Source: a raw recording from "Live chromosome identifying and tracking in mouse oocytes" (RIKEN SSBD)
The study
The authors film single live mouse oocytes in 3D through meiosis I and follow individual chromosomes, to ask how chromosome size and position on the spindle relate to segregation errors.

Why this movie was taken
It is one of nine control recordings for an experiment in which Rec8, a cohesin subunit, is degraded by Trim-Away (antibody-directed degradation). This B6D2F1/J oocyte received control IgG instead; Rec8-depleted oocytes are not in this set. Mouse age, IgG dose and treatment time are unknown. Left: maximum projection of 17 confocal planes 1.5 µm apart; magenta, H2B-SNAP (chromosomes); green, tdTomato-CENP-C (kinetochores); overlap whitish. Channel identities are inferred from appearance. Right: transmitted light, middle plane, same field. Each panel is 30.4 µm wide, only part of the oocyte. 210 frames, 3 min apart, 0 to 627 min from the start of recording. The stack was probably registered (shifting black edges) and the field seems to follow the chromosomes, so their travel through the cell is not shown directly. The spindle is unlabelled and may lie at any angle. Contrast is fixed, without bleach correction.

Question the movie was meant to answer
How do chromosomes and their kinetochores move and become arranged over meiosis I in a control oocyte, and how are they distributed if they segregate?

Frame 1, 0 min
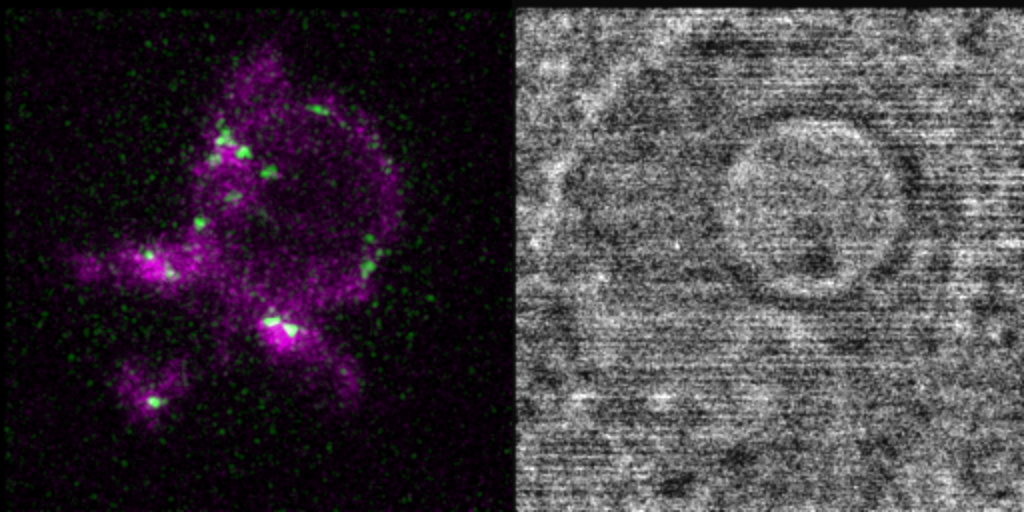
This is a mouse oocyte at prophase I, with its nucleus (germinal vesicle) apparently still intact. A normal mouse oocyte has 20 bivalents, each a pair of homologous chromosomes linked by crossovers and held together by Rec8 cohesin along the arms. Each homologue's sister kinetochores normally act as a unit, so 40 CENP-C-marked units are expected. On resumption of meiosis, the envelope breaks down, chromosomes condense and a spindle aligns the bivalents. Separase then cleaves arm Rec8 so that homologues part, while protected centromeric Rec8 keeps sisters together. Because this oocyte received control IgG, its Rec8 should be intact, giving a baseline for the depletion experiment.

For now the chromatin is still largely decondensed and shaped by the nucleolus: H2B forms a rim around a smooth body about 11 µm wide in transmitted light, the surrounded-nucleolus arrangement typical of fully grown oocytes competent to resume meiosis. The curved line beyond it is probably the nuclear envelope. CENP-C foci sit along this rim and in a few dense H2B patches outside it, probably clustered pericentromeric heterochromatin. Far fewer than 40 foci are distinguishable, probably because centromeres cluster or overlap in projection. No individual bivalents can be distinguished yet.

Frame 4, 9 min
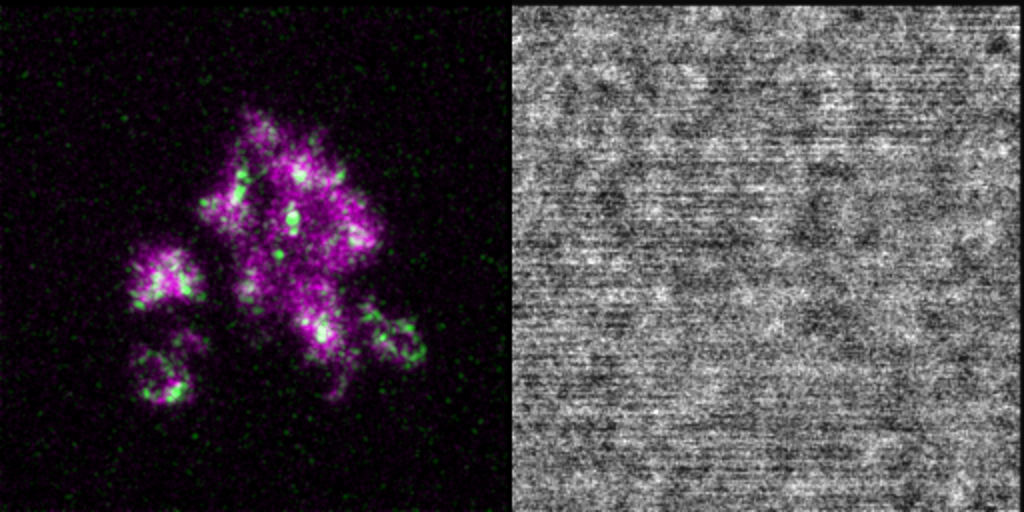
The oocyte has very probably resumed meiosis, with nuclear envelope breakdown and nucleolar disassembly inside this 9-minute window. The nucleolus is still faintly outlined at 3 min and gone by 6 min. A focus shift alone would not explain this, because the H2B rim collapses inward at the same time, as chromatin loses the surface it was wrapped around. Rising Cdk1–cyclin B activity normally drives these steps. The envelope itself is too poorly resolved to time its rupture.

H2B becomes brighter and gathers into one large irregular mass plus separate smaller clumps, so condensation is under way, although individual bivalents cannot yet be traced. CENP-C changes most between 6 and 9 min, spreading from a few compact foci to many small spots, some outlining the smaller clumps. These are too numerous and diffuse to be counted as kinetochores. Probably tagged CENP-C is binding exposed chromatin as nucleoplasm and cytoplasm mix, while clustered centromeres also begin to separate.

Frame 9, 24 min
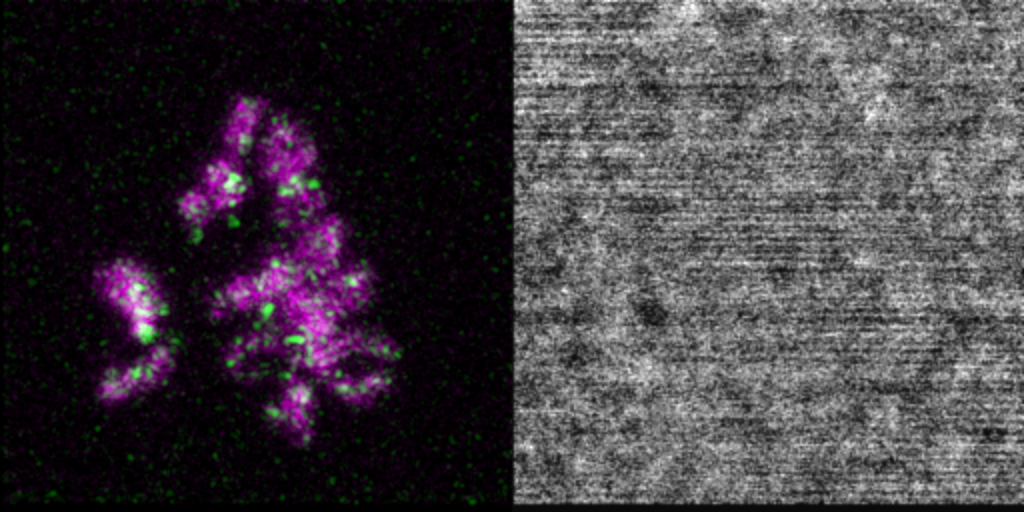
The oocyte continues to condense its chromatin, resolving it from a loose mass into thicker rods and loops, normally the work of condensins under Cdk1 activity. The change is gradual. The main mass opens into an arch by 15–18 min, and its upper part then divides into short arms. A rounded outlying clump lengthens into a rod, while a faint ring opens into a curved bar with more solid H2B. These are probably bivalents or small groups still touching, and homologues cannot yet be told apart.

CENP-C speckling along the chromatin is strongest at about 15 min, then falls by roughly a quarter by 24 min, leaving compact foci somewhat clearer. One persists at the end of the outlying rod, as expected for telocentric mouse chromosomes. The foci dim too, so the fall only weakly supports the suggestion that much of the earlier speckle was not kinetochores; unbinding, depth or bleaching could contribute.

The chromosomes remain scattered over a similar or slightly longer area, with no ring or plate yet, so there is no sign of spindle alignment.

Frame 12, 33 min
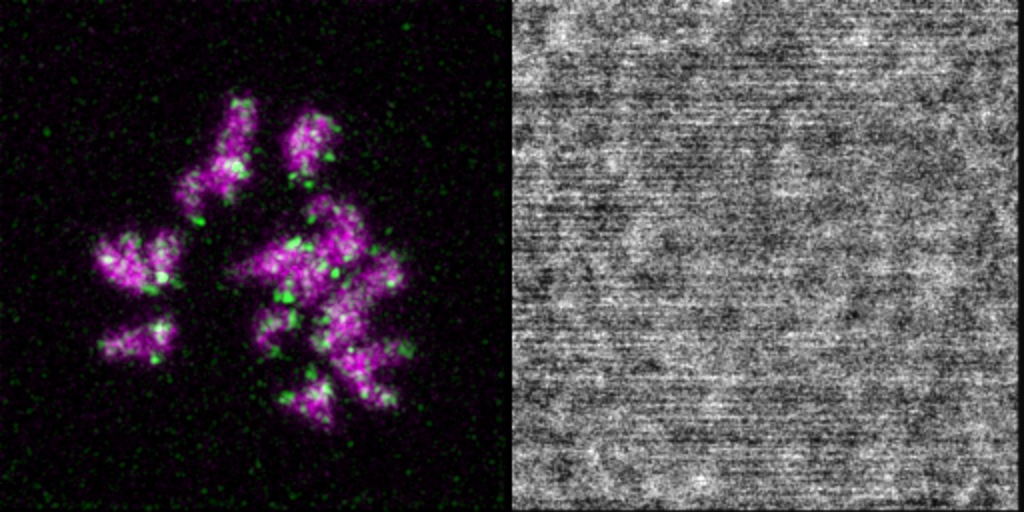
The oocyte is separating its chromatin into individual chromosomes, probably as continuing condensation resolves contacts between neighbouring bivalents. The upper-right group thins where it joins the main mass and is clear of it by 33 min, while a small curved piece below the centre becomes more distinct. The outlying rod broadens by 27–30 min into a two-lobed body about 5 µm across, so it is either more than one bivalent or one turning or folding; single bivalents still cannot be assigned with confidence.

Compact CENP-C foci now often sit at the edges or just beyond the H2B, several of them facing the chromosome-poor centre, including those on the two upper groups and the two-lobed body. This may be early microtubule engagement from a central array, but telocentric ends grouped since the nucleolar stage would look similar, and the spindle is unlabelled. CENP-C along the rest of the chromatin returns almost to its 15-minute level by 33 min, so its dip was temporary and was neither bleaching nor lasting unbinding.

The overall spread barely changes and no belt or plate has formed.

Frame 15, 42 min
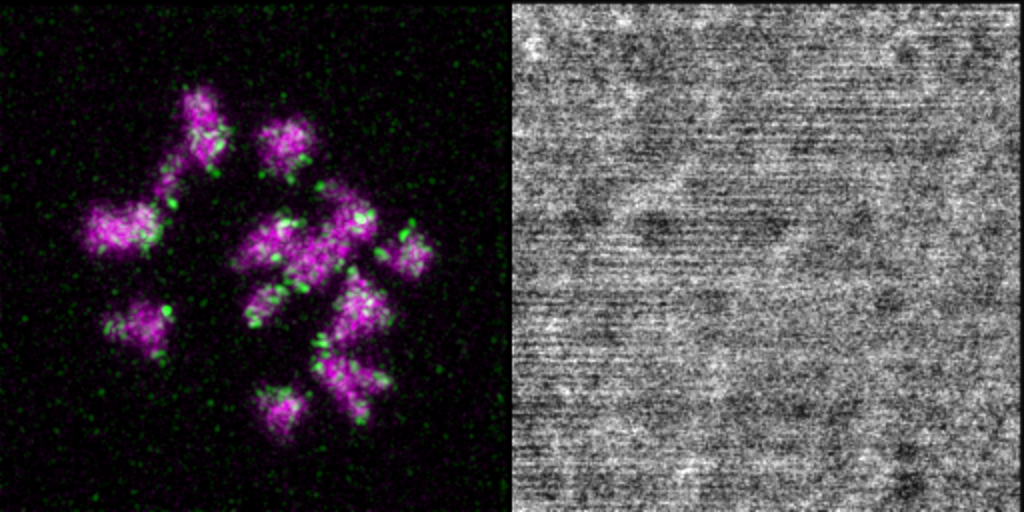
The oocyte continues to individualise its chromosomes, and they are now also spreading apart slightly. The rightmost clump pulls clear of the main mass, the mass splits above its lower lobe, and the whole set widens steadily from about 19 to 21 µm. In other mouse oocytes, microtubules assembling among the chromosomes after envelope breakdown push the arms outward before a belt forms. That could be starting here, although release of contacts during condensation, or rotation of the set, could also contribute.

The small curved piece below the centre straightens into a rod about 3 µm long, with CENP-C foci near both ends by 39–42 min. It is the best candidate yet for a single bivalent with its homologous kinetochores apart, but overlap in projection could mimic this.

Inward-facing CENP-C persists on the two-lobed body, now a compact block, and on the lower-left, bottom and upper clumps. This fits kinetochores held toward a central array while arms lie outside, but inherited centromere grouping remains possible. There is still no belt or plate.

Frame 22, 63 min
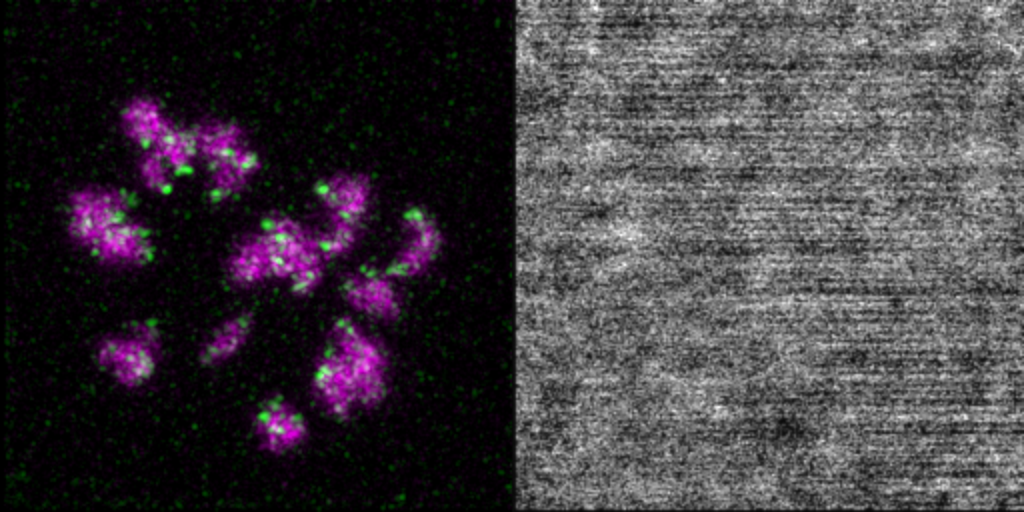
The oocyte keeps resolving its chromosomes into separate units while they rearrange around one another, about an hour after envelope breakdown. The thin strand joining the left block to the upper-left group withdraws into that group by 60 min, the small rod stands clear of the central mass from 54 min, and a clump buds from the lower-right mass by 57 min. Some contacts also form: the two upper groups come together, at least in projection, so this is repositioning as well as release. Overall spread grows by only about 1 µm, so outward pushing has slowed or is weak.

The rightmost clump becomes a crescent about 4 µm long by 57 min, with CENP-C near both ends and its bow facing outward. It is now the best candidate bivalent, perhaps with homologous kinetochores held inward by microtubules. Inward-facing foci persist on most peripheral groups despite the reshuffling, modestly favouring engagement over inherited grouping alone. The central mass remains, and there is still no belt or plate.

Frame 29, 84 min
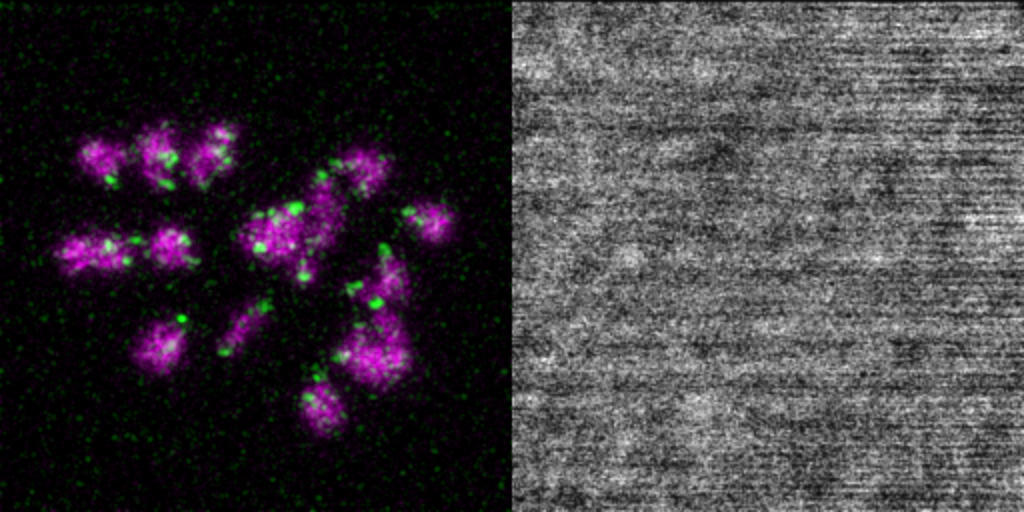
The oocyte has resolved several groups into smaller chromosome bodies, which supports continuing individualisation, probably by condensation with some help from microtubule forces. The left block stretches into a bar by 69 min, narrows at its middle and parts by 81 min; the joined upper groups become three bodies, and the central mass becomes a compact body beside a thinner strand. About 14 bodies can now be told apart, so with 20 bivalents expected, some still touch or overlap.

The small rod keeps CENP-C at both ends from 66 min and now spans about 4 µm. That persistence makes it a strong single-bivalent candidate, with homologous kinetochores at opposite ends, perhaps under tension. The crescent has become compact, perhaps by turning end-on, so its two-ended geometry is no longer usable evidence.

Compact foci project inward from several peripheral bodies, fitting engagement without proving it. The set widens by about 2 µm but shortens by a similar amount vertically, suggesting reshaping or rotation, not general expansion. No clear belt has formed.

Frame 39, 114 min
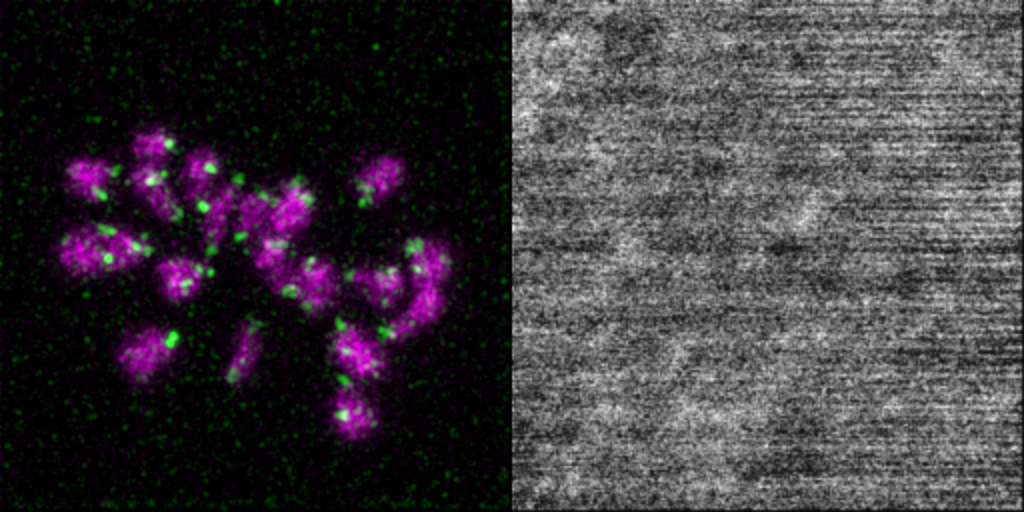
The oocyte is still rearranging its bivalents, and their individualisation is nearing completion. The lower-right mass opens into an arc by 90–93 min and separates by 99 min into a small inner body, a lower block and an outer limb. That limb then meets the rightmost clump by 105–108 min, making a curved column. The central mass opens around a gap by 105 min and unfolds into a chain by 114 min. Its ring with CENP-C at opposite sides could be a bivalent with two crossovers, but overlapping neighbours fit as well. About 17–19 bodies or lobes are now distinguishable, close to the expected 20 bivalents.

The small rod turns steeper while staying near 4 µm, with CENP-C at both ends until these foci dim by 114 min. This suggests stable, linked homologues but does not prove biorientation. Foci on several outer bodies still face inward. The set's overall extent is unchanged, so microtubule forces are probably redistributing chromosomes locally; there is still no clear belt or plate.

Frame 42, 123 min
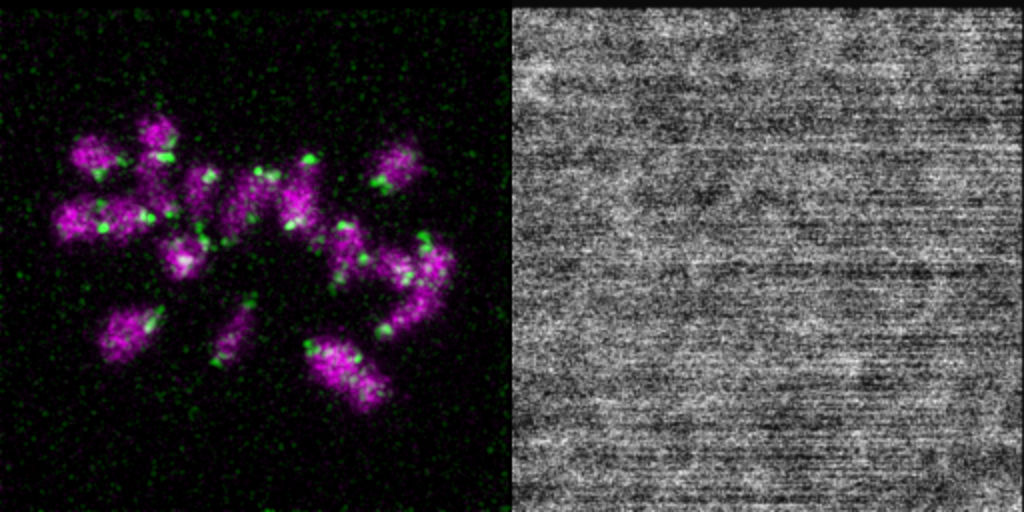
The oocyte is probably beginning to organise some bivalents along a common axis. The small rod's CENP-C foci brighten again, so their earlier dimming was not lasting kinetochore loss, and they separate from about 3 to 4 µm between 117 and 123 min. This could reflect stretching by opposing microtubule pulls, or the rod tilting into the imaging plane.

Meanwhile the central chain resolves into elongated bodies. The suspected ring becomes one with CENP-C near both ends, strengthening its bivalent reading, and a neighbour also has foci at opposite ends. Their long axes run roughly parallel to the rod's, as expected if homologues are starting to orient toward opposite sides of one spindle. With the spindle unlabelled, this remains tentative.

Other bodies are still jostling: the two lowest come together by 120 min, at least in projection, and the left block parts and rejoins. Several outer bodies keep inward-facing foci. The set's extent is nearly unchanged, and no compact plate has formed.

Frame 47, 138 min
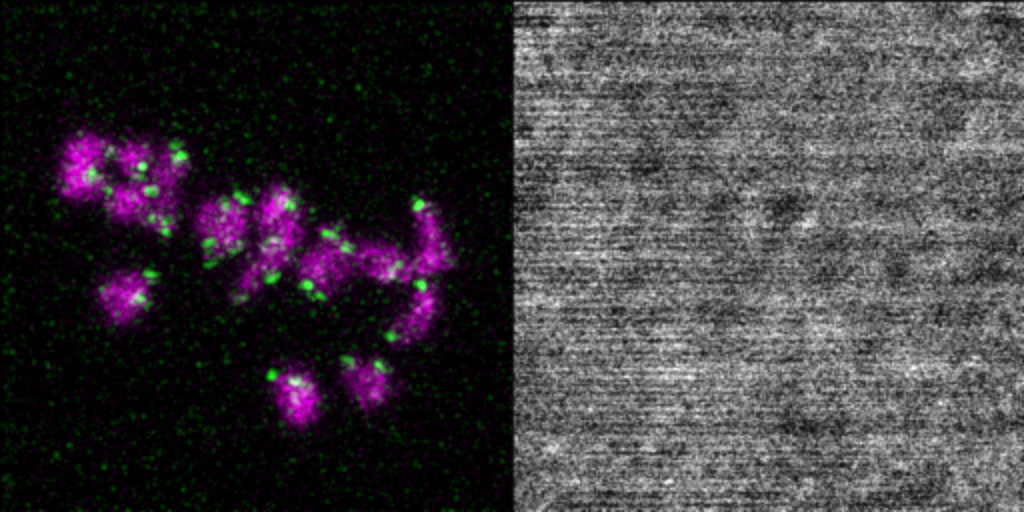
The oocyte appears to be gathering its bivalents into a loose belt, the first sign of congression. The small rod moves about 4–5 µm up into the central chain, mostly between 129 and 135 min, while the outlying body above the chain descends to meet it by 135 min. Microtubule motors or kinetochore pulling could drive this. Turning of the whole set could bring opposite sides together in projection, although the two lowest bodies stay well outside.

Several central bodies carry CENP-C at opposite ends from 126 min, with axes running across the forming oblique band. This strengthens the common-axis reading and suggests a spindle viewed roughly from the side. The rod's foci close from about 4 to 2 µm by 132 min, before it joins, so its earlier lengthening was not stable stretch.

The lowest pair separates by 132 min, with foci mostly facing the band, and the right column resolves into two elongated bodies. Alignment remains incomplete: the left group is still clustered.

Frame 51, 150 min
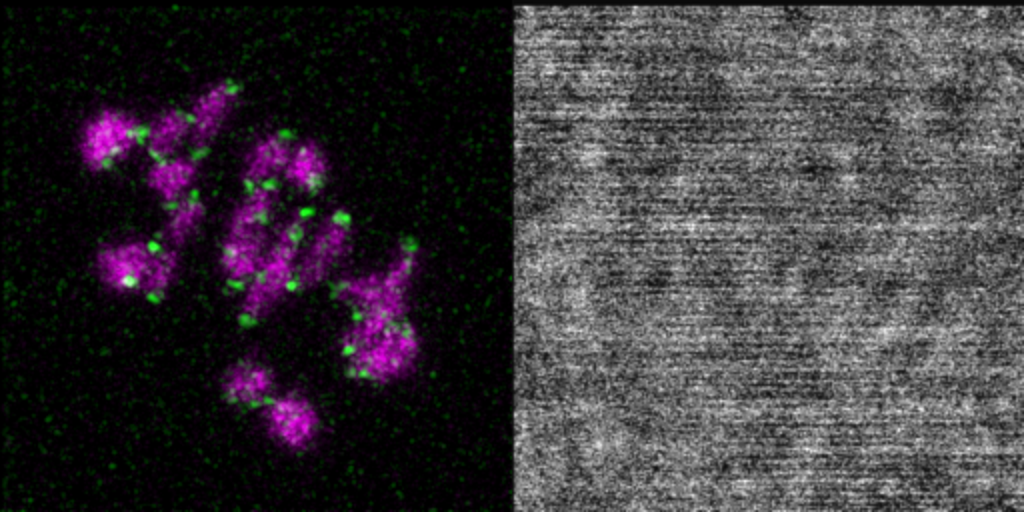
The oocyte is still sorting its bivalents, and congression proves reversible. A central group splits by 141 min: one product becomes an elongated body with CENP-C at both ends, about 4 µm apart by 144 min, while the other leaves the band and comes to lie beside the outermost low body. Conversely, one of the original lowest pair moves up to join the right group by 144 min, so the pair seen now has exchanged a member. By 144 min two rounded bodies also stand apart on the band's upper side, their foci facing inward. Lateral microtubule contacts or changing attachments could drive such two-way traffic, but projection may exaggerate it.

At the centre, neighbouring elongated bodies keep parallel axes and end-positioned CENP-C, further supporting a shared spindle axis, though not stable biorientation. The left cluster opens into a branching chain, and the right group drops and compacts, making the band steeper. The spindle may be turning while the bivalents remain incompletely aligned.

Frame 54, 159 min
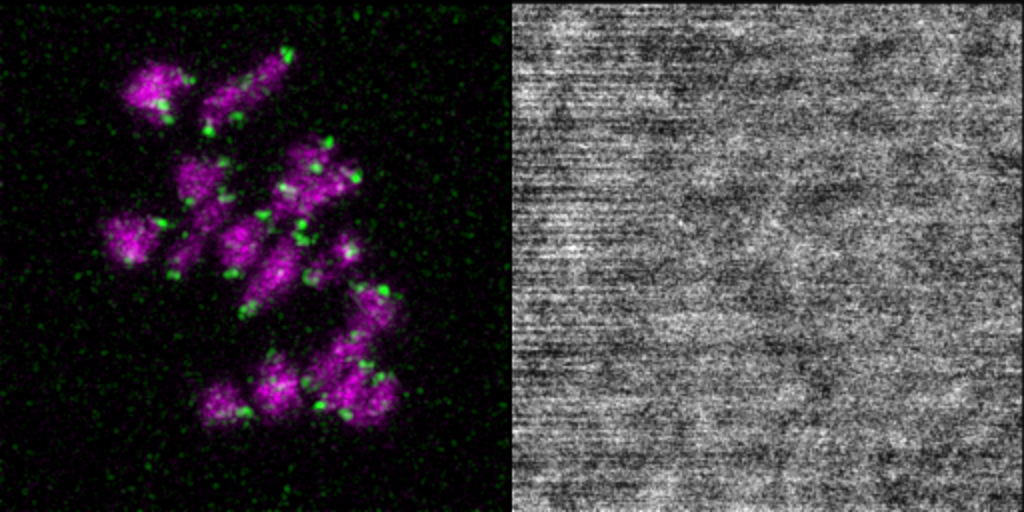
The oocyte is extending bivalent alignment from the centre into the left cluster, where elongated bodies now share the central ones' oblique axis. The two upper bodies there come into line by 153 min and separate from the body below by 156 min as a straight composite about 6–7 µm long. CENP-C at both ends and along its length suggests two staggered bivalents more than one greatly stretched bivalent. Below them, a thin body with foci at opposite ends, over 5 µm apart, emerges as the left block pulls clear, perhaps a single bivalent under tension held together by its crossover and arm cohesin.

A central group also separates by 156–159 min, leaving a compact body with foci about 4 µm apart at its two ends. Opposing microtubule pulls probably drive this ordering, but congression remains incomplete. The left block and lowest pair still lie to one side, although one of that pair approaches the right group. The set narrows by 2–3 µm while staying equally tall, so the band steepens further, perhaps through spindle turning.

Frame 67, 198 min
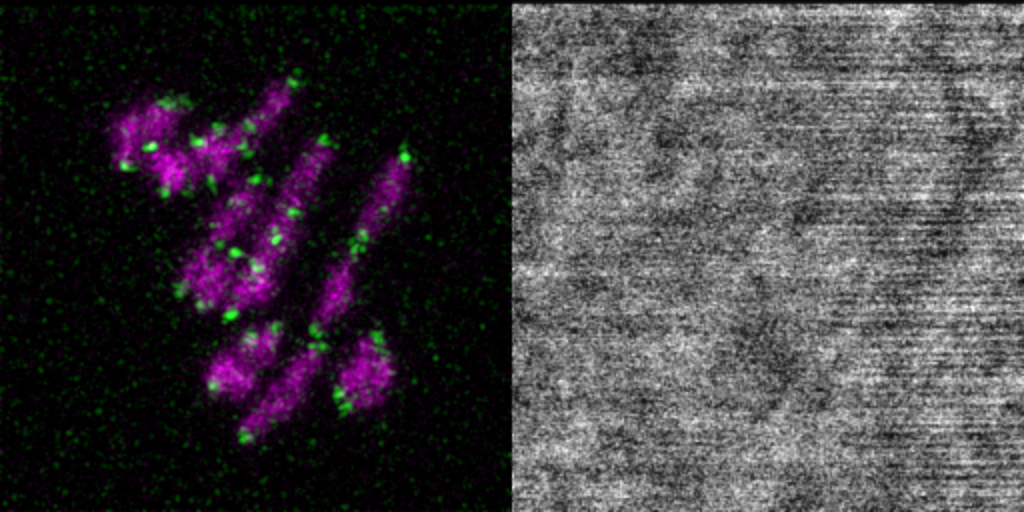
The oocyte now orients most of its bivalents along one axis, probably as homologous kinetochores attach to opposite spindle poles. By 186 min several columns of elongated bodies lie parallel across the centre and right, mostly with CENP-C near opposite ends, and this order persists to 198 min, strengthening the case for widespread biorientation. Chiasmata and arm cohesin probably hold the homologues together against that pull.

Alignment along the axis lags behind. The right-hand bodies form an end-to-end chain, and a central column about 11 µm long with internal foci probably contains staggered bivalents, so there is still no single-file plate. The left block moves up into the upper-left cluster by 192 min, and the lowest pair comes together by 180–186 min, bringing outliers closer to neighbours, at least in projection.

The upper composite shortened to about 5 µm by 171 min before gaining a neighbour, so it may earlier have been one stretched bivalent instead of two. No homologue separation is visible.

